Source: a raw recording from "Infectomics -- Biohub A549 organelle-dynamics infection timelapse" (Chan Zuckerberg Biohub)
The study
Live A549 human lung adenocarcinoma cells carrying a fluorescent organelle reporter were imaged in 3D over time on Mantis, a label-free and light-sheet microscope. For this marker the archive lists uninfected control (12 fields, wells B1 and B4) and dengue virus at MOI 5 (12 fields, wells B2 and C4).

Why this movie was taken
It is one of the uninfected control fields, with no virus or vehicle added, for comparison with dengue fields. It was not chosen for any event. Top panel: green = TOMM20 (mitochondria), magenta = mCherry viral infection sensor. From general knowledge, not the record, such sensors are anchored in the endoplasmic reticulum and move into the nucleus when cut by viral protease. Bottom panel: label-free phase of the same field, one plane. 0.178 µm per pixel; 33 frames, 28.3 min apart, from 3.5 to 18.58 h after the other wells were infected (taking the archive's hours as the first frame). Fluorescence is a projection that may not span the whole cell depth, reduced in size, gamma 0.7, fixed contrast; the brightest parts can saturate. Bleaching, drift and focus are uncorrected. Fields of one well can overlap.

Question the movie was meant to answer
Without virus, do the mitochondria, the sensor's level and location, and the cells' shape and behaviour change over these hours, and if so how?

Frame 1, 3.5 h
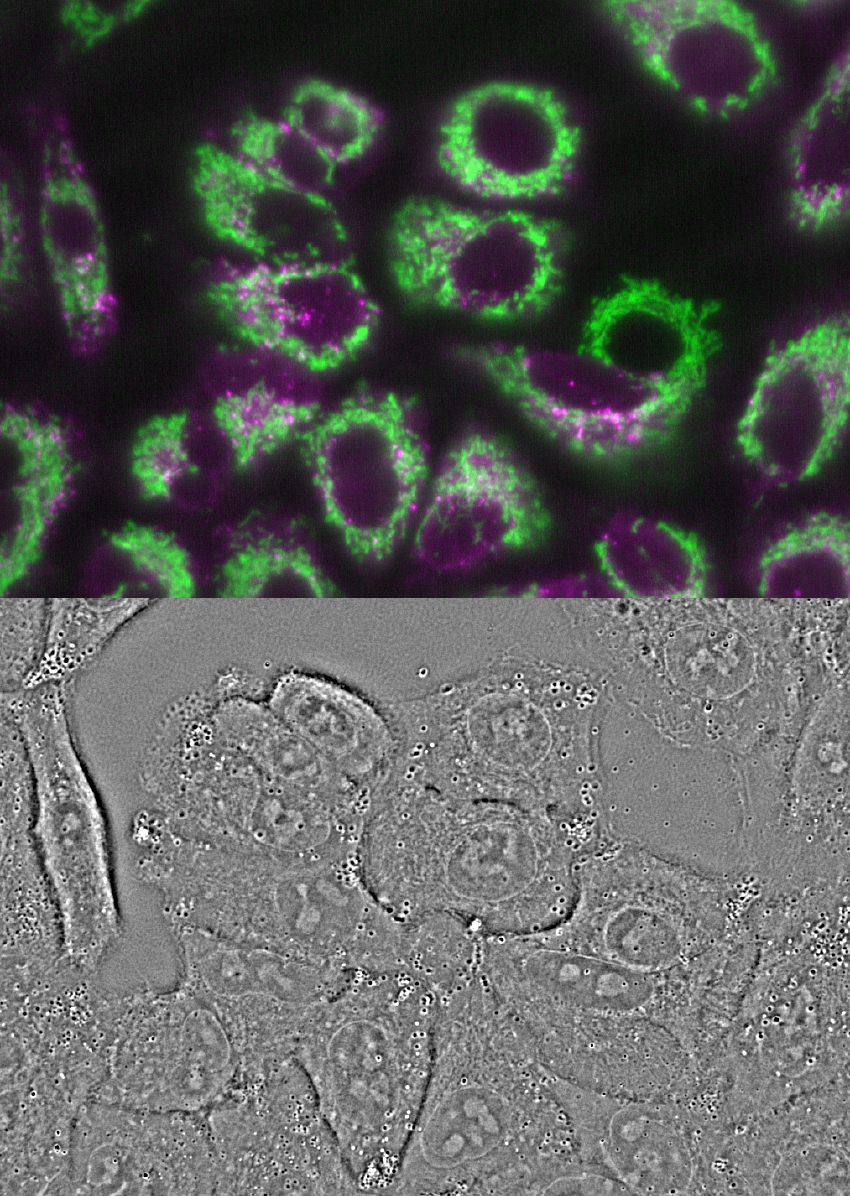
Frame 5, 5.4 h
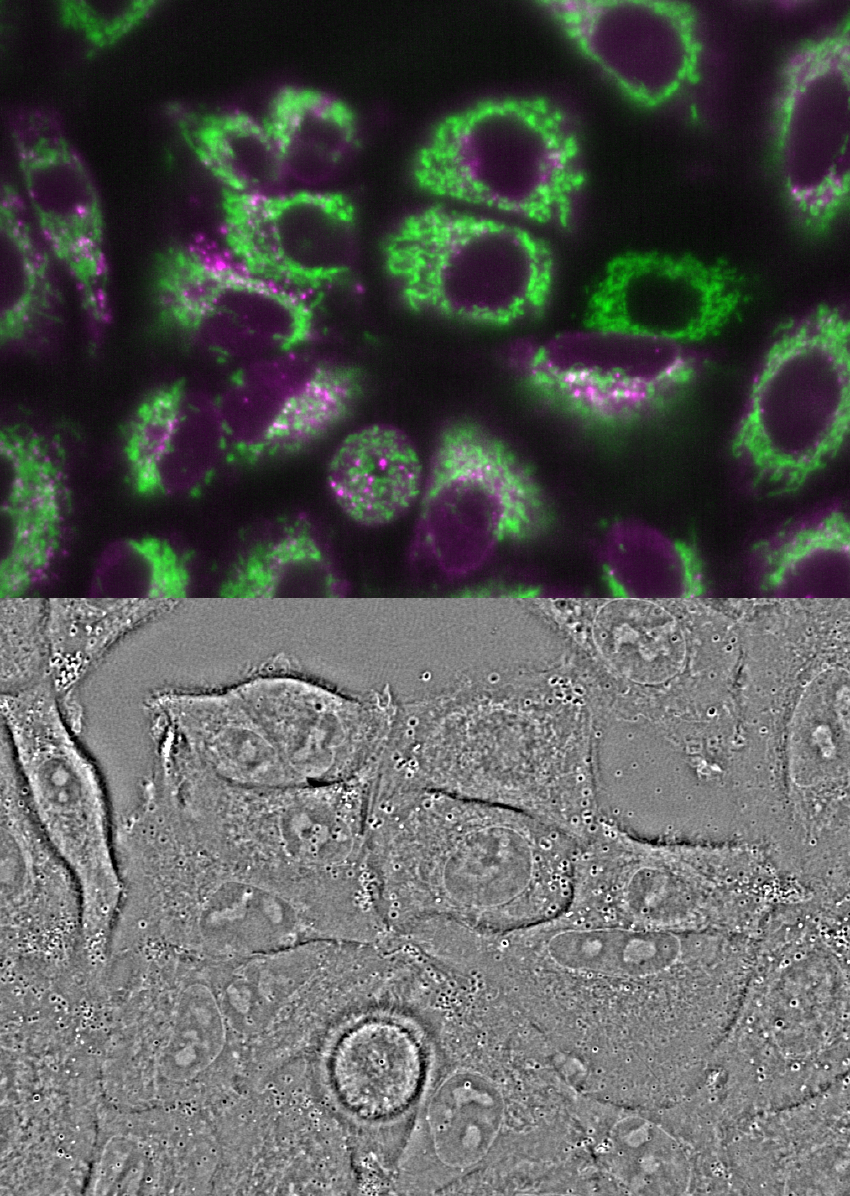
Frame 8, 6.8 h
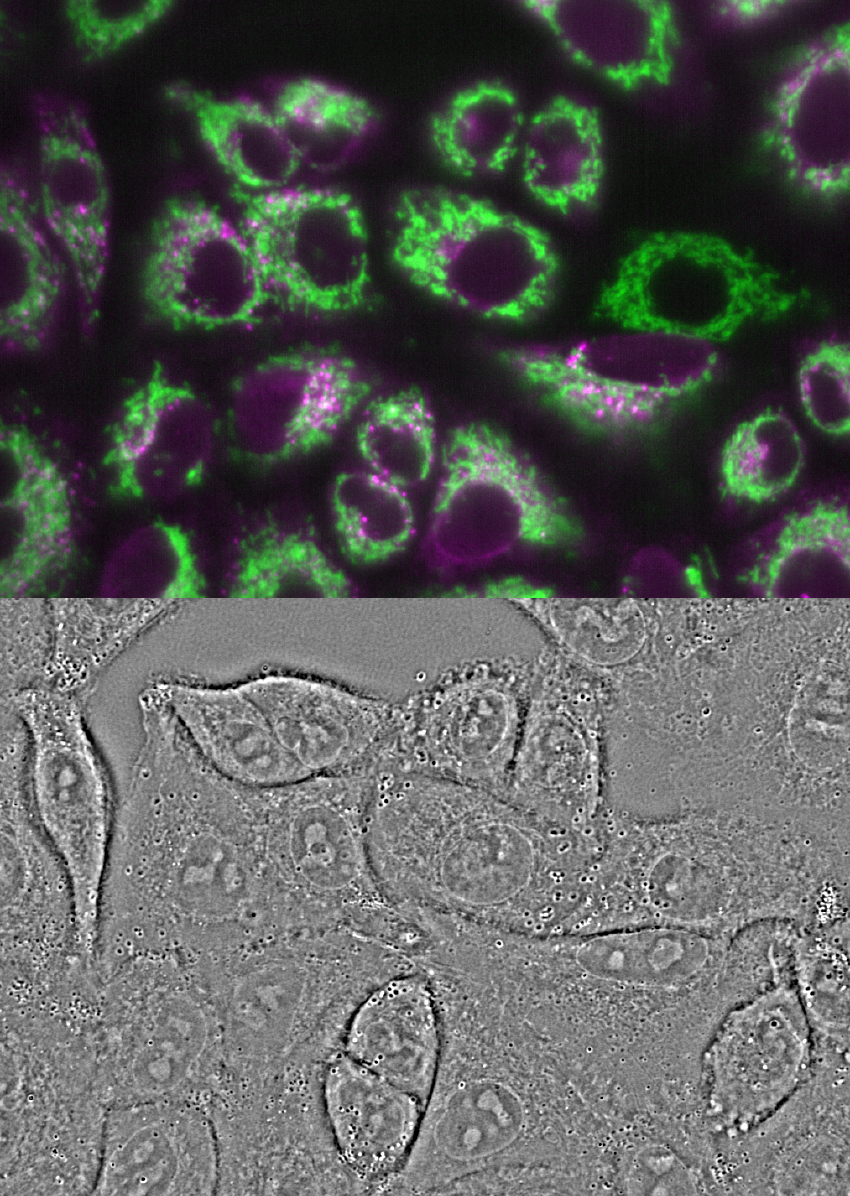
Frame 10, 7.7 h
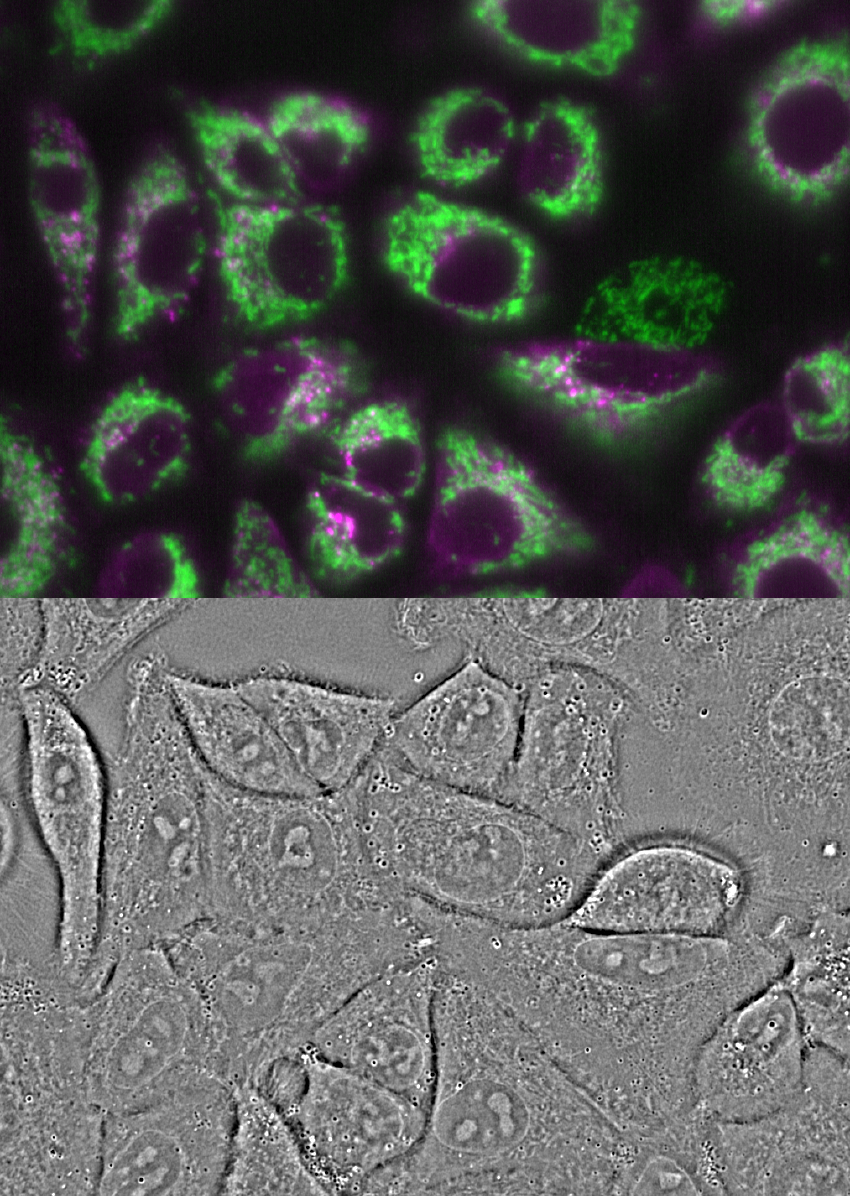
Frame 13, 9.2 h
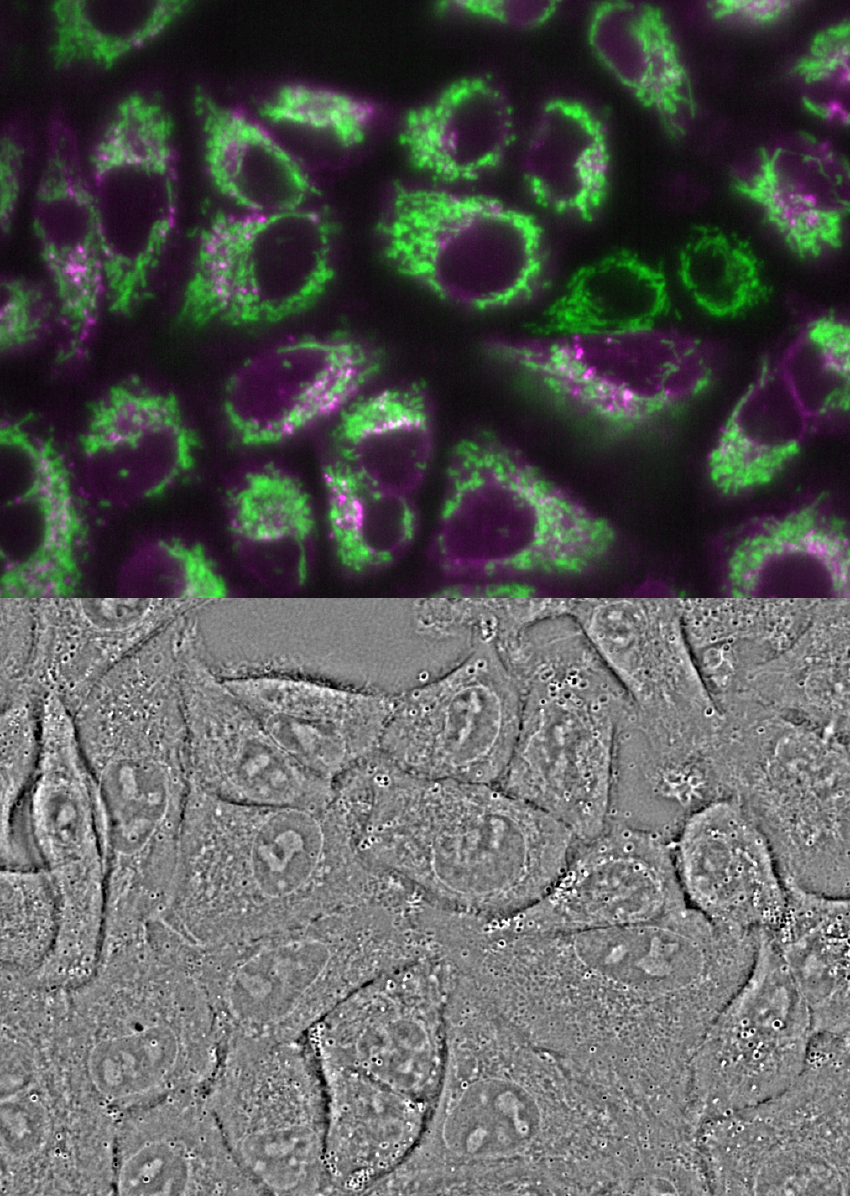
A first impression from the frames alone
The lineage without sensor keeps finer, longer mitochondrial tubules, including during mitosis. Seen: the sensor-poor cell at 7.7 h enters mitosis with short curved tubules, and its daughters are already tubular at 8.2 h. The sensor-expressing cells round with separate granules (5.4, 5.9, 15.8 h). Late in the movie the sensor-poor daughters hold long parallel filaments (about 13-18.6 h), while the nearby central cell and its daughters look granular. Known: ER contacts help set sites of mitochondrial fission. Inference: a membrane-anchored sensor, or whatever the sensor-expressing cells share, may shift mitochondria toward fragmentation even without virus. That would bias the reporter baseline used to judge dengue effects. This is one lineage; its mitotic stage, cell shape, focus and dimmer TOMM20 (less saturation, so tubules look finer) are alternative explanations.

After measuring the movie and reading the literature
Longer mitochondria in one lineage, sensor not implicated
In uninfected lung cancer cells, one of one cell families lacking the virus sensor had slightly longer-looking mitochondria, most clearly in its stretched daughter, but two fields of a separate well without the sensor show no such overall lengthening, so the sensor is not shown to be the cause.

The tests the claim most needs, stage-matched divisions and shape-matched cells in raw 3D stacks, could not be run here. What follows is one sensor-poor lineage against sensor-bearing cells of three fields, plus two sensor-free fields of another well.

The lineage is real and alone in its field (magenta/green 0.07 against 0.68). At division it shows short curved tubules, while three of four measured sensor-positive dividing cells in the movie look granular and one, at frame 6, does not.

Anisotropy of TOMM20 texture separates synthetic granules from tubules. By it, the lineage equals sensor cells before division (0.414 vs 0.419) and is higher late (0.443 vs 0.405). The late rise comes from one stretched daughter (0.483); her rounder sister, equally without sensor, scores 0.411. Two weaker measures disagree: object aspect ratio (2.76 vs 2.51) and skeleton length (10.5 vs 9.5 px) favour the lineage already before division, and the round daughter stays above sensor medians in both. A small lineage-wide difference is therefore possible. Finer mitochondria are not shown: width is 4.77 vs 4.87 px.

The sensor explanation fares worse. Neither of two B1 fields without sensor is more tubular overall (0.401, 0.400, against 0.410-0.414). Late in the movies B1 and B4 are equal (0.408 vs 0.405), with B1 skeletons slightly longer (10 vs 9 px). The lineage exceeds matched B1 cells too (+0.016), so it is unusual among sensor-free cells. mCherry level relates weakly and inconsistently to anisotropy (rho -0.12, -0.12, +0.02).

Division is unsettled. Three of 16 sensor-positive dividing cells are as tubular as the lineage. Yet five sensor-free divisions trend more elongated (about 0.40 vs 0.37, p 0.05-0.075; aspect ratio p 0.003-0.09 across masks). Without the lineage that suggested the idea, p is 0.08-0.15. Fragmentation deepens from prophase to metaphase and reverses by cytokinesis (PMC8595210), so stage alone could produce this.

Projection and focus could contribute: depth may be partly missed, sharpness tracks anisotropy in two of three B4 fields, and the lineage is sharper late. Saturation is rare.

No paper accompanies the record. An ER-anchored sensor paper tests viral yield, not mitochondria, in the passages read (PMC9640912); a contact-site ER protein can fragment mitochondria (PMC5358331), so the mechanism is plausible but untested here.

Seen: slightly longer mitochondria in one lineage, clearest in a stretched daughter. Inferred: variation in shape and mitotic stage. Not shown: any effect of the sensor.

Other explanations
1. The sensor fragments mitochondria in interphase. For: lineage higher late, its secondary measures higher throughout, rho -0.12 in 2 of 3 fields. Against: 0 of 2 B1 fields, coherence equal before division. About 8%.
2. The sensor (or its cell line) increases fragmentation in mitosis only. For: 5 sensor-free versus 16 sensor-positive divisions, coherence about 0.40 vs 0.37, p 0.05-0.075; aspect ratio p 0.003-0.09 depending on mask. Against: stage unmatched, cells hand-picked, several metrics, B1-only coherence p 0.08-0.15, skeleton length p 0.06-0.17. About 20%.
3. A clonal difference of this lineage unrelated to sensor. For: aspect ratio and skeleton length higher in mother and both daughters; lineage exceeds matched B1 cells. Against: n of 1, small, coherence equal before division. About 12%.
4. Focus or projection sampling. For: sharpness correlates with coherence in 2 of 3 B4 fields (rho 0.29, 0.25, but 0.02 in the third) and the lineage is sharper late (0.209 vs 0.190). Against: +0.014 remains after matching. A contributor, about 30%.
5. Dim TOMM20 makes tubules look finer. For: lineage dimmest at frames 10-13. Against: brightness matched leaves +0.014; no brightness relation among sensor cells; saturation rare. About 10% as main cause.

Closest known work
Nearest: PMC8595210 (opened, passages): review; mitochondria fragment from prophase, most at metaphase, and elongate again at telophase/cytokinesis. Same: granular dividing cells, tubular daughters. Differs: no sensor comparison. Left as new: only an unproven trend by sensor status in division.
PMC9640912 (opened, passages): ER-anchored dengue protease reporter with mCherry in U2OS, uninfected controls; burden test in the passages read is viral yield (no difference), not mitochondria.
PMC5358331 (opened, passages): overexpressed non-myristoylated Stbd1, a contact-site ER protein, fragments and clusters mitochondria; makes the mechanism plausible, but is not a reporter.
PMC9068774 (search opening only): loss of ER-shaping proteins gives hyperfused mitochondria.

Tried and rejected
Not run: stage-matched mitoses, direct cell-shape matching, raw 3D stacks, sensor-poor patches in dengue movies. Skeleton length merges in dense networks and was non-monotonic on synthetic images, so it is secondary, though it favours the lineage. First per-patch run gave no output and was rewritten. First mitotic crop list was off-centre for several cells, corrected in a check. Mitotic comparison repeated with three masks and extra smoothing. Blurred B1 frames exist (5 and 19 in one field) and were not excluded from the unmatched medians. Patches are repeated measures of the same cells, so patch-level p values were not relied on.

